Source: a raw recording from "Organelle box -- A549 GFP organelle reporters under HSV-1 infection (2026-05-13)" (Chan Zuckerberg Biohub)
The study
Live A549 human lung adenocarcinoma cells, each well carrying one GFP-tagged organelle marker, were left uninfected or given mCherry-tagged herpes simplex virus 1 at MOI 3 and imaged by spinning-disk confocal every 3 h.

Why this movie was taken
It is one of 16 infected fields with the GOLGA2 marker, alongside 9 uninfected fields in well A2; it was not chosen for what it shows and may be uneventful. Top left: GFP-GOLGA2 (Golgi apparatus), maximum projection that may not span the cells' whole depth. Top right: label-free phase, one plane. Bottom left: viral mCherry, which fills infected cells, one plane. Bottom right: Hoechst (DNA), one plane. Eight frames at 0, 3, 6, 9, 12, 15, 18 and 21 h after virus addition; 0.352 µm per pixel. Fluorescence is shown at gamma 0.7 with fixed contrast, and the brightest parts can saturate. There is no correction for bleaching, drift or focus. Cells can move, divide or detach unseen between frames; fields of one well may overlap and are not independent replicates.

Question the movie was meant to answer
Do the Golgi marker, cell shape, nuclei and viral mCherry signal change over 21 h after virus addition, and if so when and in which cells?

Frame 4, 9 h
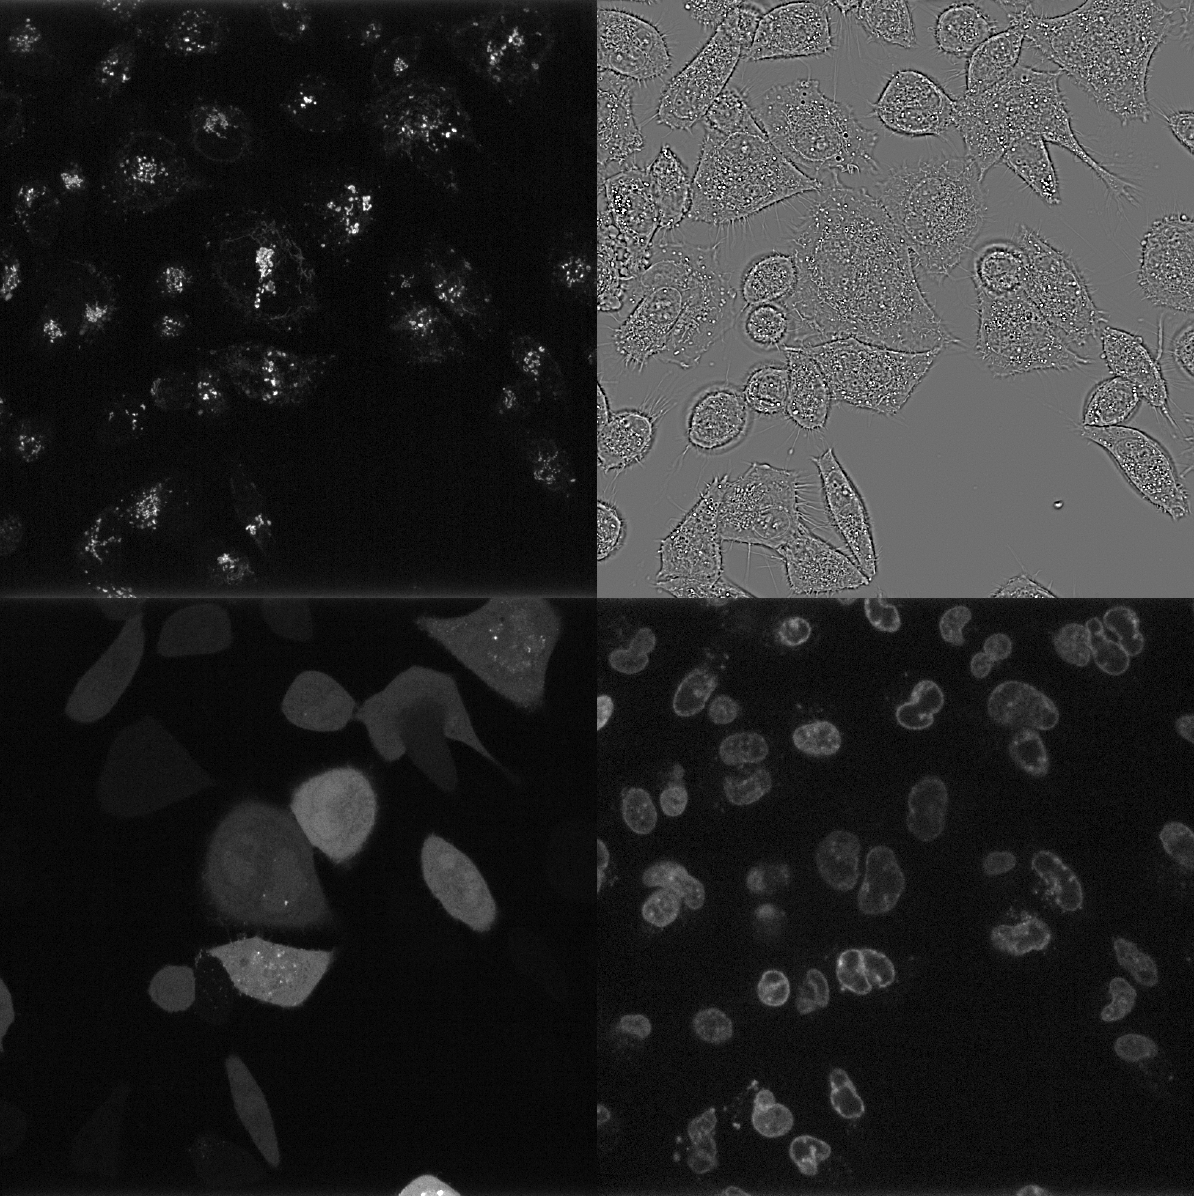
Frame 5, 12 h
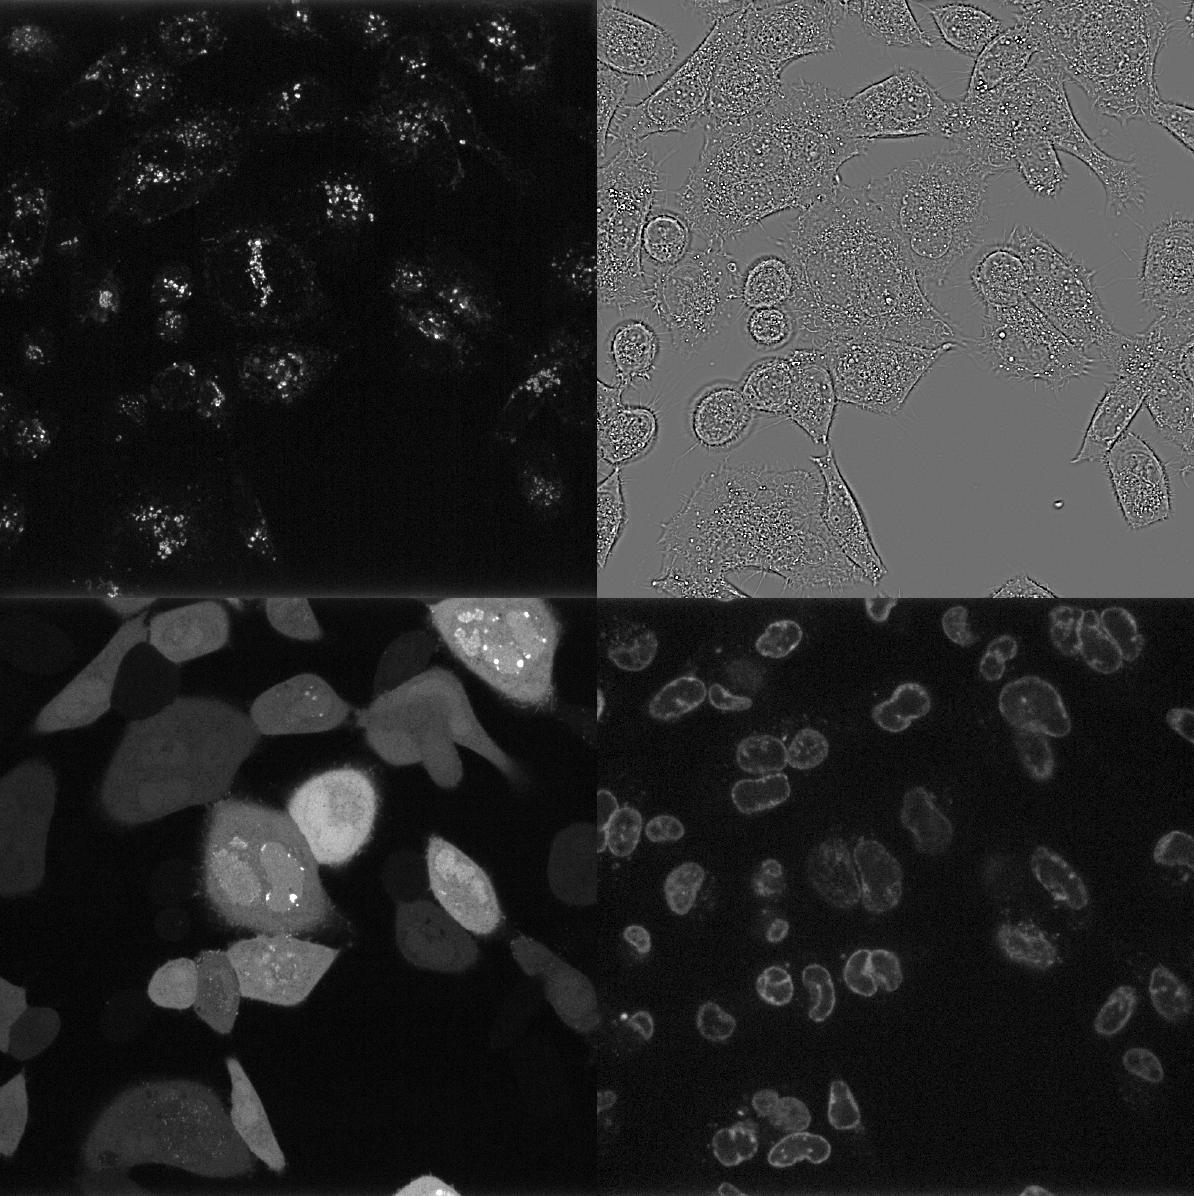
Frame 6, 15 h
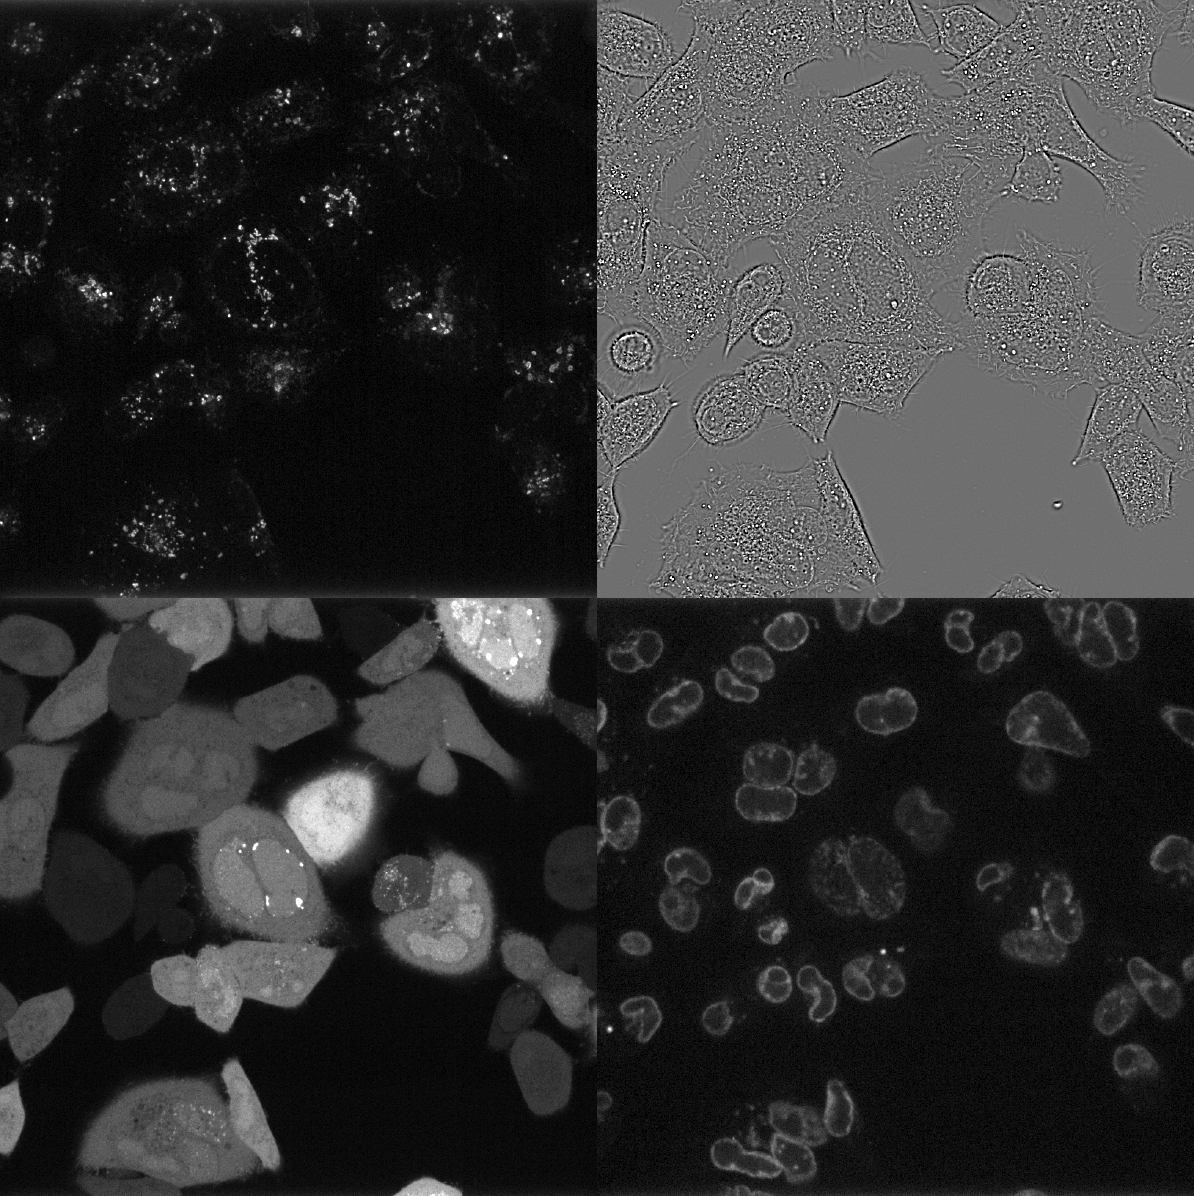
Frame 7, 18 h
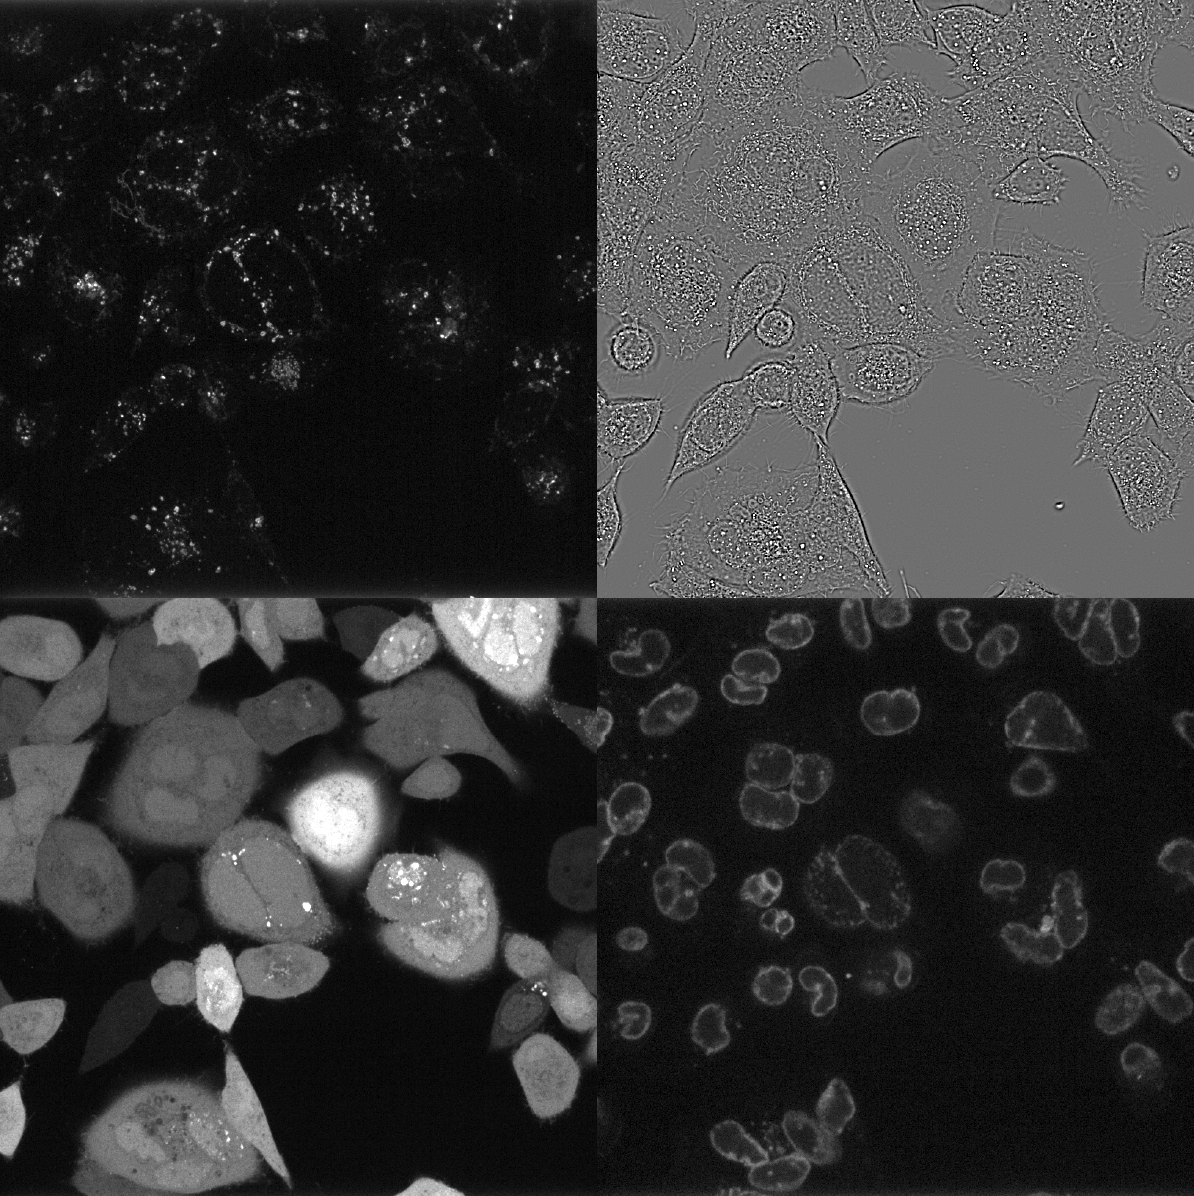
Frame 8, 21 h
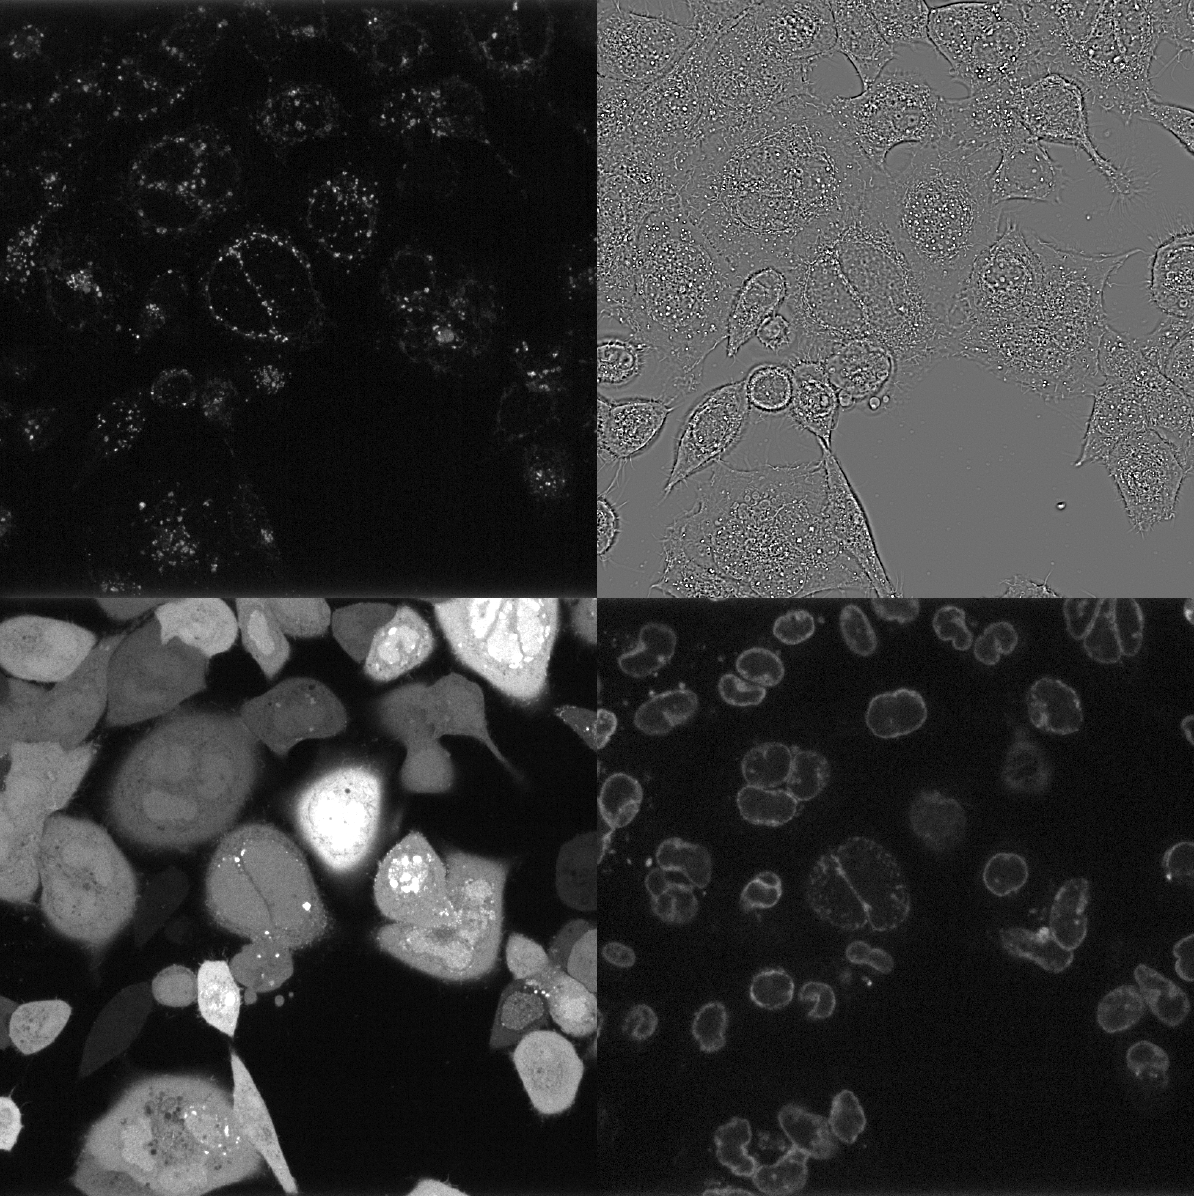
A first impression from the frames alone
Golgi fragments re-form as a beaded necklace on the nuclear outline and along the seam between nuclei. Seen: a single GOLGA2 column between two nuclei at 12 h breaks up at 15 h, and by 18-21 h separate puncta trace the joint outline and the seam. Puncta also ring the nuclear region of the neighbouring bright cell, which shows no sign of fusion. Random dispersal would not predict a rim pattern. Established: in myotubes, microtubule nucleation and Golgi elements move to the nuclear envelope, and without microtubules Golgi fragments sit near ER exit sites. Inference: infected cells may adopt a nuclear-envelope-based Golgi organisation, and the ring in an unfused cell suggests fusion is not required. The seam may have a different origin from the ring, as remains of the original column trapped between swelling nuclei. Swollen nuclei squeezing the cytoplasm into a thin rim is the simplest alternative.

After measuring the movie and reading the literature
Broken Golgi can ring swollen herpes-infected nuclei
In a minority of herpes-infected lung cells the broken-up Golgi ends as a ring of dots around the swollen nucleus; crowding into the remaining cytoplasm could explain this in the one fused cell measured, but the cause was not tested.

The pattern is real, and its cause is untested: there was no 3D stack, cell-depth measurement, or microtubule, centrosome or ER marker.

In the central two-nucleus cell (1 of 1 named), a Golgi column between the nuclei at 9-12 h frays at 15 h, and by 18-21 h dots trace the joint nuclear outline and the seam. At 21 h dots were densest in the seam (0.098 per um2) and rim (0.068) and rare over the rest of the disc (0.017). The cell is probably a two-cell fusion, since two Golgi bodies are seen at 3-6 h.

Is this an envelope-based Golgi? The evidence is split. Against a special attraction: the median distance of dots from the outline at 21 h was 0.79 um, within the 0.35-1.76 um expected for random placement in cytoplasm that thins towards the cell edge; and the brightness-weighted Golgi share within 2 um of the nuclear edge was no higher in infected (0.58, n=72) than control nuclei (0.64, n=43). For one: in the same cell the share of dots within 1.5 um exceeded the same kind of null at 15, 18 and 21 h (p 0.015-0.034, a check, a cruder mask); and, counting all dots equally, near-edge shares at 21 h were higher in four infected fields (0.48-0.59) than in two controls (0.38, 0.41). Larger infected nuclei did not have more near-edge signal (rho -0.22, p=0.06), which crowding would predict, and one ring, in B10, forms with wide cytoplasm.

I favour crowding, at about 60%, because the nuclei swell (706 to about 990-1085 um2) as the cytoplasm thins, and late Golgi fragmentation is already known. The seam is most simply the old column trapped between nuclei (inference).

Even rings are a minority: 4 of 72 infected and 1 of 43 control nuclei at 21 h, a difference too small to rest on. What separates the groups is wider angular spread (0.40 vs 0.26), meaning fragmentation and dispersal. Single-nucleus rings, picked by eye in 3 of 3 other infected fields, suggest that fusion is not needed. The named bright neighbour is a weak example, and regular beading was not supported.

The maximum projection could turn a shell into a ring if it missed the cell top and bottom. Muscle GM130 is itself limited to the equator, so the empty disc decides nothing.

The nearest paper opened, PMC9262197, shows GM130 dispersal in HSV-1-infected U2OS cells. What remains is a late ring and seam in A549, not found in the passages read; the most relevant older paper was not open. One well per condition limits every comparison.

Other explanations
1. Attraction or tethering of Golgi fragments to the envelope, as in muscle (about 20%). For: the near-edge excesses of checks, the B10 ring, rings in unfused cells; muscle GM130 too is limited to the equator (Figure 7 caption), so an empty disc does not refute it. Against: no excess in a check or in the weighted score of; no marker test.
2. Fragments held at perinuclear ER exit sites or by ER condensed at the nuclear rim (about 12%). For: ER condensation at the rim in HSV-1 is cited in PMC9262197. Against: no ER marker.
3. Projection or focus (about 6%): a maximum projection missing the cell top and bottom would empty the disc and make a shell look like a ring. It could produce the ring appearance, though not the loss of the column or the sideways spread. Dots over the disc in the neighbouring cell show they can be seen there in that cell.
4. Fusion-specific pattern (about 2%): rings in single-nucleus cells speak against it.

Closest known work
Nearest, opened: PMC9262197. Same: HSV-1 at MOI 3, same protein (GM130 = GOLGA2) becomes punctate and widely distributed. Differs: fixed U2OS at 6 h; no nuclear ring in the passages read. Left as new: the late ring and seam, live to 21 h in A549.
PMC7948757 (opened): late Golgi fragmentation with loss of the centrosome; microtubule bundles round the juxtanuclear region; no Golgi ring in passages read.
PMC6992570 (opened): GM130 dispersed through the cytoplasm of infected endothelial cells; no ring in passages read.
PMC6080407 (opened): cis-Golgi label gone by 16 h in infected Vero; here GFP puncta persist to 21 h.
PMC3246457 (opened): muscle Golgi fragments along the nuclear envelope, GM130 equatorial; same shape, no virus.
PMC2882321 (opened): ICP0 dismantles microtubules.
PMC11265375 (opened): cites late organising centres on dispersed Golgi in infected fibroblasts.
PMC7725499, PMC7290758 (abstracts only): Golgi-nucleus tether; Golgi encircling the nucleus in G2.
PMC189685 (Avitabile 1995): not open, and may already show this.

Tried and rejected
Regular bead spacing: not supported, flawed outline. All-puncta ring count: scored control cells with faint vesicles and merged nuclei as rings, so replaced by a brightness-weighted score; its near-edge result, which goes against crowding alone, is kept in the report. Cell mask of a check cut by straight lines; a check used a new mask and also a different statistic, so the two are not a like-for-like check. First 21 h outline merged a lower neighbour. Bleed-through: rejected. Last literature search failed, quota used.

